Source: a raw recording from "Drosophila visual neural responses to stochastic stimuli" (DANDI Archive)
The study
The authors image neurons of the motion-detection circuit in the optic lobe of living flies viewing visual stimuli. They alter ion channel expression in single cell types to ask how the timing of excitatory and inhibitory inputs relates to the speed tuning of the direction-selective T4 and T5 cells.

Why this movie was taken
It is one of many recordings made to measure responses of individual cell types with and without such manipulations; this excerpt was not chosen for its content. It shows a female Drosophila melanogaster with RNAi against the calcium channel cacophony in Tm3, an excitatory medulla input to T4. Tm3 carries the voltage indicator ArcLight, which dims slightly on depolarisation. One greyscale two-photon panel (930 nm excitation) shows fluorescence. The 195 frames span 0 to 59.69 s, about 0.31 s apart, each averaging 4 raw frames; times assume 13 Hz (a series header says 3 Hz, taken as an error). Averaging hides faster changes, and voltage signals may be too small to see. Contrast is fixed, with 1 px smoothing and 2x enlargement. Stored frames appear already motion-corrected, so black margins or jumps can occur; bleaching is uncorrected. Horizontal stripes or uniform flicker are probably stray stimulus light. The stimulus shown and its times, the scale and the orientation are not recorded.

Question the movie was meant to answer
How does ArcLight fluorescence in Tm3 neurons with cacophony RNAi behave over time during a visual stimulus session?

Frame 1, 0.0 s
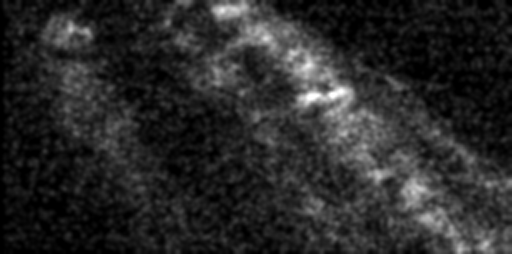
Tm3 neurons link early visual processing to motion detection, tiling the medulla without keeping strictly to single columns. From other work, Tm3 depolarises to brightening. Its main input, L1, releases less glutamate in light, but the sign inversion is shared: glutamate-gated chloride channels are needed somewhere in the network, not in Tm3 alone, and GABA contributes (PMC6845231). Tm3's axon carries this ON signal to the deep medulla, where it probably releases acetylcholine onto T4 dendrites (PMC5435463), and on to the lobula.

Cacophony is the pore-forming subunit of the fly's main presynaptic calcium channel. Its knockdown should weaken transmitter release from Tm3, and could also reshape Tm3's own voltage response if calcium current helps set how fast the cell depolarises and recovers. ArcLight sits in the membrane and tests the latter: depolarisation should dim it slightly.

Here, Tm3 membrane fills an oblique, patchy band, with fainter strands alongside and a separate dim zone across a dark gap. The band is probably a medulla layer where neighbouring arbors pack together, and the dim zone may be another arbor layer or the lobula terminals. The brightest patches probably hold more labelled membrane or indicator; brightness alone does not reveal voltage. This frame therefore gives a starting level, not evidence of rest or response.

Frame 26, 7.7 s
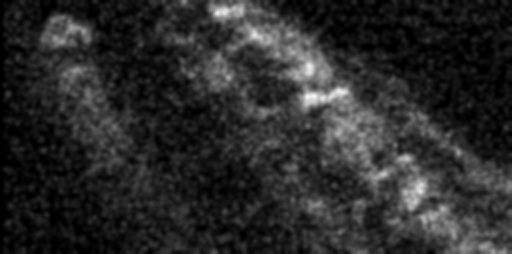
Tm3 membrane in the half of the band nearer the rim-like profile dims by about 5% from 6.5 to 7.4 s and has largely recovered by 7.7 s, while the far half does not. The shapes of the arbors do not change with it. That is the size and sign expected of a graded depolarisation in part of the layer, since ArcLight dims by a few percent, but one event cannot exclude a small change of depth. No dimming moves along the band. Columns viewing different parts of the stimulus may depolarise at different moments, so the two halves need not agree.

The brightest patch weakens by about 8% at about 1.5 s and is above its mean by 3.1 s. Its changes of outline from frame to frame are no larger than photon noise would make on a fixed structure.

At the end of the dim zone, the profile averages into two adjacent rings around dark centres. Indicator in the membrane of two cell bodies would look like this, and from other work Tm cell bodies lie in the cortex outside the medulla (PMC6797552). If so, the dim zone beside them would be distal medulla rather than lobula. Thin processes also cross the dark gap, probably Tm3 axons linking the layers.

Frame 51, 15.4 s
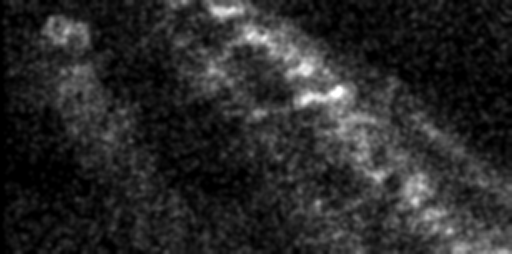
The Tm3 arbors show no lasting dimming here: the half of the band nearer the two rings stays mostly within about 5% of its usual level, with a dip of that size for only two frames at 14.5–14.8 s. A large depolarisation held for seconds across the layer is therefore unlikely, but brief graded responses remain possible. ArcLight reacts within tens of milliseconds (PMC3842285), so averaging over 0.3 s would blunt them.

The brightest patch is a short neurite crossing the band obliquely. Its inner half, toward the dim zone, looks broken into spots at 8.9 s and joined by 11.7 s, but photon noise on unchanging membrane gives breaks of this kind, so they report neither movement nor voltage.

Averaged over this interval, a faint strand runs without a break from the neurite's inner end to the next, dimmer arbors. Its course is too steady to be noise. It is probably part of an axon linking arbor layers, the route by which graded depolarisation would reach output synapses, where cacophony normally admits the calcium for release. ArcLight cannot show whether that release is reduced.

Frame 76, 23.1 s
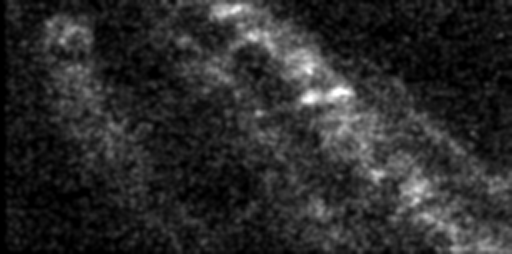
The Tm3 arbors show no clear voltage response. The half of the band nearer the rings is only about 2% low from 16.0 to 17.2 s, about 10 s after its earlier dimming, then runs up to about 5% high, and nothing travels along the band. The layer also shows no obvious bleaching, so a slow loss is not hiding a sustained depolarisation.

The bright neurite keeps two swellings joined by a thinner, dimmer bridge, which fits varicosities (swellings that often hold synapses) on one process. The bridge averages about 70% as bright as the swellings, and its apparent breaks and refills stay within what photon noise would produce. The faint strand from its inner end seems to come and go in single frames but is present when they are averaged, so the link toward the dimmer arbors is real, though it could belong to another cell.

The dark pocket between the band and the dimmer arbors persists, two rounded spaces separated by a weak ridge. It is probably filled by unlabelled neurons or glia.

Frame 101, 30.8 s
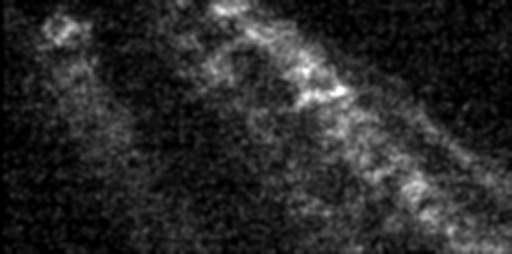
Tm3 membrane dims again: the half of the band nearer the rings falls from about 3–4% above its usual level at 24.3–25.2 s to about 5% below it from 26.5 to 28.0 s, then recovers by 28.6 s. This comes about 20 s after the first such dip, with the weak one midway, so the cells may be depolarising to a stimulus repeated about every 10 s. The far half changes little, and the arbors keep their shape and sharpness, which speaks against defocus. A small shift in depth is not fully excluded.

A visual response would be expected even with the knockdown. The RNAi acts in Tm3, leaving the channel intact in L1 and other inputs, so visual drive should still reach Tm3. The loss should mainly weaken Tm3's output and may alter the size or time course of its own depolarisation, which this movie alone cannot judge.

The bright neurite's bridge looks filled at 25.5 s, thin at 29.5 s and continuous at 30.8 s. Photon noise alone would give this variation on one varicose process. The faint strand from its inner end keeps the same course toward the dimmer arbors.

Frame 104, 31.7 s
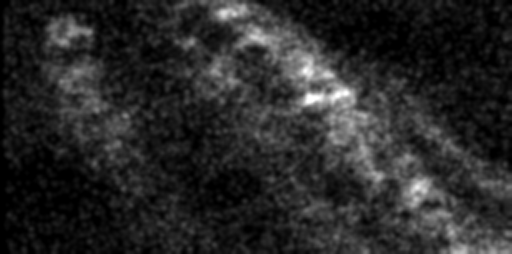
The Tm3 arbors show no resolvable voltage change over this 0.9 s: the band stays within about 4% of its usual level and nothing spreads across columns. The bright neurite's inner end looks ragged, then compact by 31.7 s, and its bridge seems narrower. Real voltage changes would not reshape membrane, and these shape changes are no greater than the scatter that photon noise gives a fixed process.

The same holds for the thin processes outside the band, the dim zone and the rings at its end. Their changes do not persist from frame to frame and are not shared, as they would be if the brain had moved to a new depth for a second. Sideways jitter of the brain is present but remains below a tenth of a ring's width.

The arbors are therefore probably being sampled at one stable depth. This matters for the physiology, because slower brightness changes shared by many arbors cannot simply be dismissed as focus.

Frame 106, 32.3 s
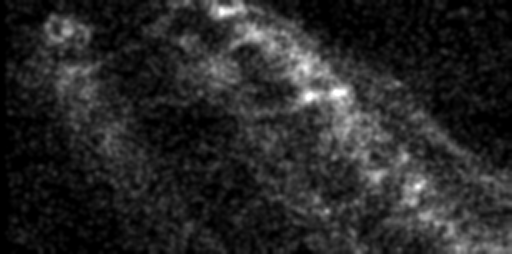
The Tm3 arbors show no voltage response over this 0.6 s; their ArcLight level stays about 2% below usual near the rings, within the scatter of single frames. The bright neurite's bridge seems to fill at 32.0 s and nearly vanish at 32.3 s. The second frame is among the lowest values for the bridge, but photon noise would produce such a frame occasionally on a fixed neck. It persists for one frame only, so it does not report depolarisation confined to the bridge, nor a return to an earlier depth.

The faint strand from the neurite's inner end is plain at 32.3 s on its usual course toward the dimmer arbors. Its steady path supports a real process continuing from the neurite, probably a stretch of Tm3 axon between arbor layers. If they are one cell, a depolarisation should spread through both and dim them together; nothing of that kind is resolved here.

The dark centres of the rings and the thin processes outside the band also look clearer, but these gains are within noise.

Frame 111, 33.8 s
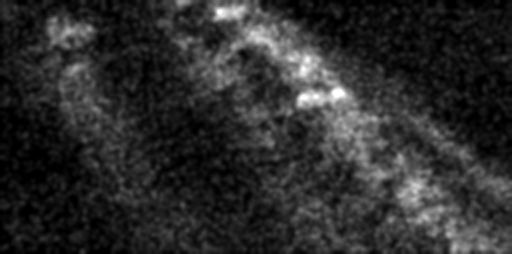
Tm3 membrane begins to brighten across much of the band, from about 2–4% below its usual level at 32.3 s to about 8% above it in the frame at 33.8 s. The half nearer the rings gains most. ArcLight brightens on hyperpolarisation, so this could be a graded swing away from the depolarised direction, for example between stimuli. Small brain movement in depth could also raise the signal, although the arbors do not become systematically sharper. Neither reading says whether cacophony loss changes the response.

The bright neurite's swellings look joined again by 32.6 s, and the strand from its inner end looks weaker by 33.5 s. Changes of this size are expected from photon noise on fixed structures, and the frame at 33.5 s is also slightly soft. The rings' centres vary for the same reason.

Labelled membrane arches around the dark pocket from the band toward the dimmer arbors. With the faint strand, it probably forms the walls of the pocket: Tm3 processes passing between arbor layers around an unlabelled space.

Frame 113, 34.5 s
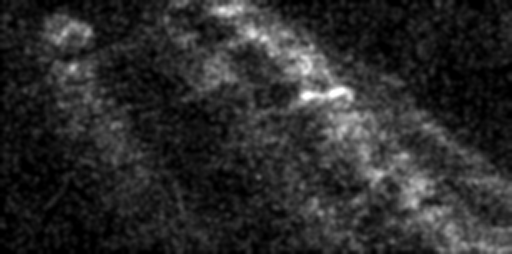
The Tm3 arbors remain slightly brighter than usual, about 4% on average across the band, but no voltage response can be isolated in these 0.7 s. The bright neurite looks broad and ragged at 34.2 s and slender at 34.5 s, with two swellings, a continuous bridge and an outer end that hooks into the band. Its outline is within what photon noise produces on a fixed process, so neither the sharper swellings nor the bridge shows hyperpolarisation.

The two swellings, bridge and faint strand together fit one varicose process that continues toward the dimmer arbors, probably an axon passing between layers. This is the path a graded depolarisation would take to the output synapses. The arch beside the dark pocket looks less continuous in these frames, but it stays on a fixed course and noise explains the gaps.

Hair-thin strands appear in and beside the dim zone. Tm3 processes do cross this gap between the band and the dim zone, so some may be real axons, but one frame is too noisy to follow them.

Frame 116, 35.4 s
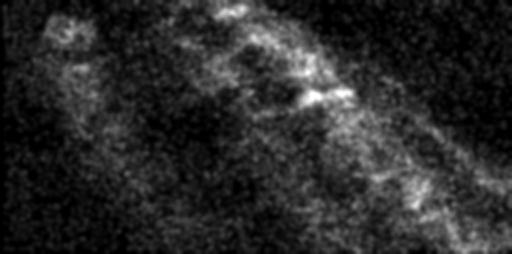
Tm3 membrane is now about 5% brighter than usual across the band, with the half nearer the rings about 8% up at 34.8–35.1 s. A shared rise held over several frames is a better candidate for physiology than any change in outline: with ArcLight it would mean a relative hyperpolarisation, though a slight change of depth could do the same.

The bright neurite loses its outer hook, and its bridge seems thin at 34.8 s, full at 35.1 s and its inner swelling broader at 35.4 s. The bridge at 35.1 s is the brightest of these views, but photon noise on a fixed neck covers the range, so no local voltage change is shown. The rings vary independently, as noise would.

The hair-thin strands seen in the dim zone at 34.5 s are not distinct now, which is expected of processes close to the noise. The strand outside the band keeps its course. It is a small bundle of thin processes lying outside the arbors and converging as they run, more like Tm3 axons than another arbor layer. The dark pocket remains a real unlabelled space.

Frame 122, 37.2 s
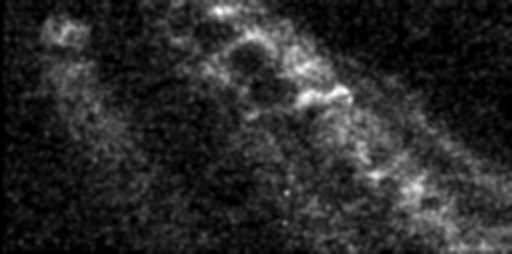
Tm3 membrane dims abruptly after about 3 s of raised signal. The half of the band nearer the rings is 6–9% bright at 35.7–36.3 s, then drops by about 11 points to about 5% below its usual level at 36.6 s and returns close to that level by 37.2 s. This falls about 10 s after the dip of 26.5–28.0 s, so a repeated stimulus that depolarises part of the layer is plausible. The drop is carried by brightness, not by a change in arbor sharpness, and the bright neurite looks dimmer at 36.6 s with the rest of that half. A small movement in depth remains possible.

The neurite's bridge looks broken at 35.7 s, joined from 36.0 to 36.6 s, ragged at 36.9 s and joined at 37.2 s. These outlines vary no more than noise allows on a fixed process.

Labelled membrane encloses the dark pocket at 37.2 s, where it shows two rounded spaces with a weak ridge between them. The profile at the end of the dim zone appears as two adjacent rings at 36.0 s, as expected for two neighbouring cell bodies.

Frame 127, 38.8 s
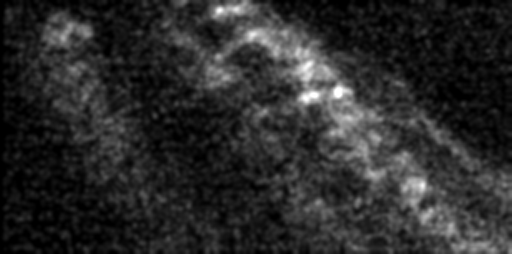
The Tm3 arbors return to near their usual ArcLight level, within about 5% in single frames, with no dimming that lasts or spreads across columns. The drop at 36.6 s is therefore followed by a quiet period rather than a continued depolarisation.

The bright neurite looks continuous through 38.5 s, then shows two compact swellings at 38.8 s with little bridge between them. Current should pass easily through so short a neck, so a depolarisation confined to it is unlikely. The same neck appears thin in scattered single frames and recovers in the next, as photon noise would make it; there is no need to invoke a tilt of the tissue.

The processes outside the band keep their course and seem sharper from 37.8 s, while the membrane along one edge of the dark pocket seems lost by 37.5 s. These opposite changes are not lasting and fit independent noise on fixed anatomy. The arch on the pocket's band side is clear at 38.8 s. The ridge dividing the pocket into two rounded spaces is faint and hard to see in single frames.

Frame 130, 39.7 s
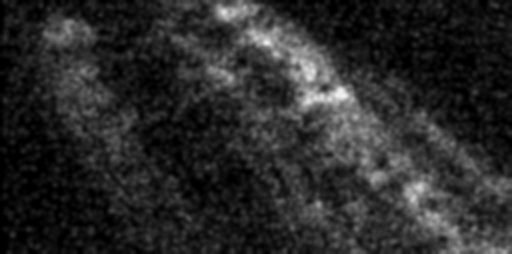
The Tm3 arbors show no dimming that lasts: the half of the band nearer the rings stays 1–5% above its usual level from 38.8 to 39.7 s. The bright neurite's two swellings look joined again at 39.1 s and stay joined, consistent with one continuous process and a fine neck.

At 39.7 s the whole label loses fine contrast by about 12% without losing total signal, and the neurite becomes dimmer at its peaks but broader. Depolarisation would dim the neurite without widening it, so this frame is better explained by blur, probably the brain moving while the frame was averaged. It is one of the few frames in which movement rather than photon noise is clearly involved.

The strand outside the band turns from a thin line to a wider strip along the same course. It is made of more than one thin process, and blur merges them, so its width does not mark a layer of fine branches. The arch beside the dark pocket comes and goes with noise, while the pocket itself persists.

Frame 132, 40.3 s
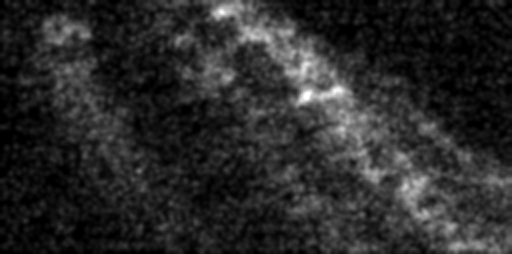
The Tm3 arbors show no voltage response over this 0.6 s; their total signal stays within about 3% of usual. The broad, ragged label of 39.7 s sharpens by 40.0–40.3 s. Recovery within one or two frames supports brief brain movement during the earlier frame. The bright neurite then regains two swellings and a continuous bridge, and its inner swelling looks compact and bright at 40.3 s. The sharper image concentrates the same membrane signal, so this is not evidence of hyperpolarisation.

Farther along the band, the smooth label breaks into patches, and one rounded patch appears as two spots at 40.0 s before merging into a wedge. Neighbouring Tm3 arbors probably do pack here as small branches, but photon noise accounts for their rearrangement; real branches do not move this fast, and a shared depolarisation would dim them without moving them.

The rings at the end of the dim zone keep their dark centres to within noise, and the processes outside the band keep their course.

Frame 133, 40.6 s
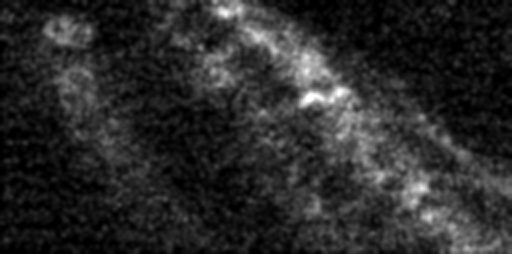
The Tm3 arbors show no separable voltage response in this single 0.3 s step, and their signal is about 3% above usual. The bright neurite's compact inner swelling now looks like an arch running into the bridge, with a narrow kink before the outer swelling. Growth cannot bend a neurite this fast, and a voltage change could alter its brightness but not redraw it. Photon noise on a fixed, varicose process is enough to explain the change. Sharpness is the same in both frames, so a new depth need not be assumed.

The profile at the end of the dim zone shows a nearly complete rim around a mottled darker centre, with a second oval outline next to it. The pair fits two adjacent cell bodies with ArcLight in their surface membrane; large terminals are less likely but not excluded. The processes outside the band look more continuous along their usual course, again within noise.

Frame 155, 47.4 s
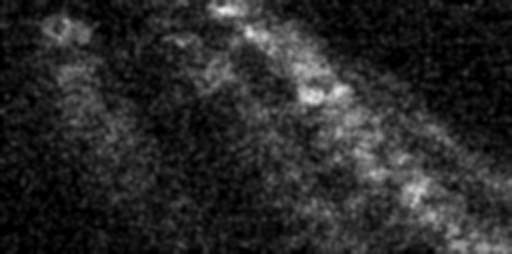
Tm3 membrane dims for about a second at the end of this interval. After staying close to its usual level from 40.6 to 46.2 s, the half of the band nearer the rings falls to 3–6% below it at 46.5–47.1 s and 11% below it at 47.4 s; the far half falls less. This comes about 10 s after the drop at 36.6 s and about 20 s after the dip of 26.5–28.0 s. ArcLight dims on depolarisation, so a recurring visual response in part of the layer is plausible. The arbors keep their arrangement and lose little sharpness, but a small shift in depth could still contribute.

The bright neurite shares this dimming. Its broader inner swelling at 47.4 s is a change of outline that photon noise can make; the neck is near its average strength there and is weaker at 46.8 s.

The three or four beads at 45.2–46.2 s, and the curved strand reaching the inner swelling at 46.2 s, last too briefly to count as anatomy. The faint strand toward the dimmer arbors and the two outlines at the end of the dim zone keep their places, supporting a real process and two real cell profiles.

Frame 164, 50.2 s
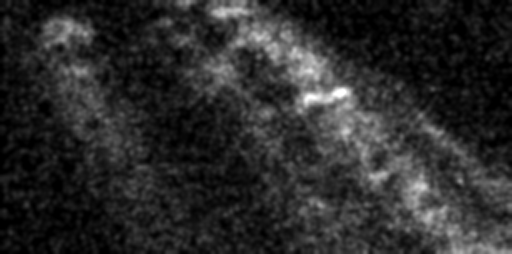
Tm3 membrane completes a dimming and recovers. The half of the band nearer the rings is still 8–9% below its usual level at 47.7–48.0 s, about 4% below at 48.3 s and back to it by 49.2 s. The whole event lasts about 2 s and averages nearly 7% in that half. The far half dims by about 3%. A graded depolarisation shared by many arbors would look like this. The pattern is uneven across the labelled tissue, so a simple change in laser power is unlikely, but a slight tilt of the brain in depth could also be uneven. Nothing is seen to travel from column to column.

The bright neurite follows the same fall and rise. It looks slender and continuous by 50.2 s, when its peaks are brighter as the band is also about 3% up. Its extra beads do not persist; two swellings are the safer reading.

The faint strand looks clear at 48.6 s in line with the inner end and then fades, and the rings and outer processes vary in opposite ways. These are noise-level changes on fixed anatomy.

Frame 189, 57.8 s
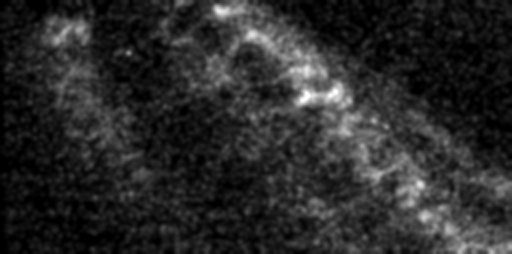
The Tm3 arbors hold a near-usual ArcLight level for most of this interval, then the half of the band nearer the rings dips by about 7% at 57.2 s and stays about 3% low to 57.8 s. It is a weak event, but it comes about 10 s after the dimming of 46.5–48.3 s, where a response to a repeated stimulus would be expected. No change travels across columns.

The patchier band and the bright neurite's changing neck, thin at 52.6 s and full at 54.2 s, stay within what photon noise makes of fixed membrane. Some softness at 57.5 s is probably blur from sideways brain movement. By 57.8 s the outer swelling looks broader and bent; this too is an outline change and not a sign of voltage.

The faint strand reaches from the neurite's inner end toward the dimmer arbors, always on the same path, and labelled membrane arches from the band on the other side of the dark pocket. They are probably Tm3 processes crossing between arbor layers, with an unlabelled space between them.

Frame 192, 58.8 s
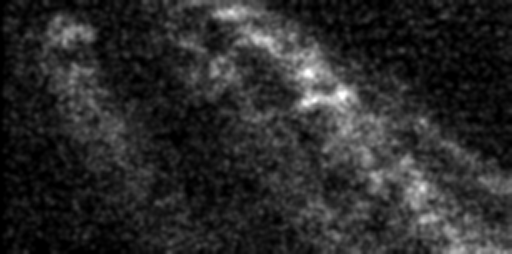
The Tm3 arbors show no lasting voltage change here; the band stays within about 3% of its usual level from 57.8 to 58.8 s. The bright neurite shows two swellings and a slender bridge by 58.2 s. The inner swelling looks brighter at 58.5 s and the outer one at 58.8 s. Swellings joined so closely should share nearly the same voltage, and this exchange of brightness is no larger than photon noise gives two steady swellings, so it reports no local response.

Farther along the band, a fine branched shape at 57.8 s gives way to rounded patches by 58.2 s. This is too fast for growth or retraction and is likewise noise on packed arbors.

The brain does shift sideways slightly in the frame at 58.8 s, by under a tenth of a ring's width, which may fray some edges. The rings, the arch beside the dark pocket and the strand keep their positions. The arch and strand run between the band and the dimmer arbors, though single-cell continuity remains unproven.

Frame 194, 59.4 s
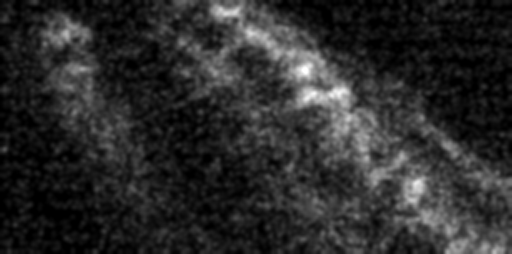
The Tm3 arbors brighten by about 3–4% at 59.1–59.4 s, soon after the weak dip of 57.2–57.8 s, with no change that travels across columns. The rise could be part of a slow voltage swing, but it is too small to assign.

The bright neurite stays joined while its swellings broaden and even out. At 59.1 s the whole label loses fine contrast by about 11% while its total signal is not reduced, so blur from brain movement within that frame probably smooths both the neurite and the band. By 59.4 s the image is sharper again. A short oblique shape then appears beside a rounded patch farther along the band, but one noisy frame cannot make it a matching branch of another Tm3 cell. The processes outside the band and the rings vary within noise.

Over this near-minute, the half of the band nearer the rings has dimmed repeatedly about 10 s apart, most clearly at 6.5–7.4, 26.5–28.0, 36.6 and 46.5–48.3 s. This suggests a visual response in Tm3 despite the knockdown. Judging how cacophony loss alters it would need responses aligned to the stimulus and compared with control flies.

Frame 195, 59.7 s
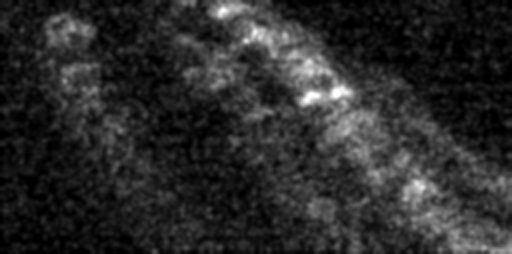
The Tm3 arbors show no separable voltage response in this last 0.3 s step; the band remains about 2% brighter than usual. The bright neurite's even swellings look like two compact, brighter ones with a thinner neck, and a bright spot beside it gives way to a diffuse patch. ArcLight changes by only a few percent, far too little to erase a spot, and a depolarisation would not redraw membrane. Photon noise on fixed arbors is enough, helped by a slightly sharper image after the blur at 59.1 s.

The short oblique shape farther along the band is no longer distinct, as expected of noise rather than a branch. At the end of the dim zone, the rim-like profile shows its darker centre and a second rim lies next to it, as expected for two adjacent cell bodies outlined by membrane indicator. The processes outside the band look broad and patchy along their usual course.

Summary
Tm3 neurons carry graded ON signals from lamina inputs, especially L1, to T4 dendrites in the deep medulla. From other work, brightening depolarises Tm3 (PMC6845231), and cacophony normally admits the calcium that drives its transmitter release. RNAi should therefore weaken Tm3's output and might also reshape its voltage.

From 0 to 59.7 s, Tm3 membrane kept the same arrangement: a patchy band of arbors, a bright neurite with two swellings, thin converging processes outside the band, an unlabelled pocket, and a separate dim zone ending in two rings. Bleaching was absent. Fine outlines flickered from frame to frame, but the neurite's neck varied no more than photon noise would make on fixed anatomy. Movement through focus is not needed to explain it; a few frames, such as 39.7 s, were blurred.

Brightness did change. The half of the band nearer the rings dimmed by about 5% at 6.5–7.4 and 26.5–28.0 s, fell abruptly at 36.6 s after 3 s of raised signal, and dimmed by nearly 7% at 46.5–48.3 s. Weak dips near 16–17 and 57 s fit the same spacing of about 10 s.

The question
This movie answers the question partly. ArcLight in Tm3 with cacophony RNAi has a stable baseline and, in part of the layer, dims for one to two seconds about every 10 s. Depolarisation dims ArcLight, so these dips are probably visual responses to a repeated stimulus. The recurrence is unlikely to be chance in that half of the band, and is absent in the far half. Similar recurrences of about 10 s, with dips of about 2–4%, occur in four of five other recordings of the set, including the control fly, at different phases. No dimming travels across columns.

The cause is not proven. Stimulus times are not recorded, the dips vary in size, and a small stimulus-linked movement in depth could add to them, although the image does not lose sharpness during them. One control recording cannot show what the knockdown changes. Stimulus-aligned averages for each arbor, in many flies, would be needed.

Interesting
1. Tm3 membrane borders a persistent dark pocket made of two rounded spaces. An arch and a faint strand run past it between the band and the dimmer arbors, probably Tm3 processes linking layers; in other flies of the set, similar spaces alternate with crossing axons. I am confident the space is real, but not what fills it. Glial and neuronal co-labels, with a tracheal stain, would test this.

2. The dim zone ends in two adjacent rings, present in every average. Cell bodies outlined by membrane indicator are the best reading. If they are Tm3 somata, which lie outside the medulla, the dim zone is probably distal medulla. I am sure of both rings and unsure of their identity. A z-stack would settle it.

3. Dimming is strongest in the half of the band nearer the rings, at 26.5–28.0 and 46.5–48.3 s. That half may view a different part of the stimulus, respond more strongly, or move more. Mapping receptive fields alongside an inert membrane marker would separate these.

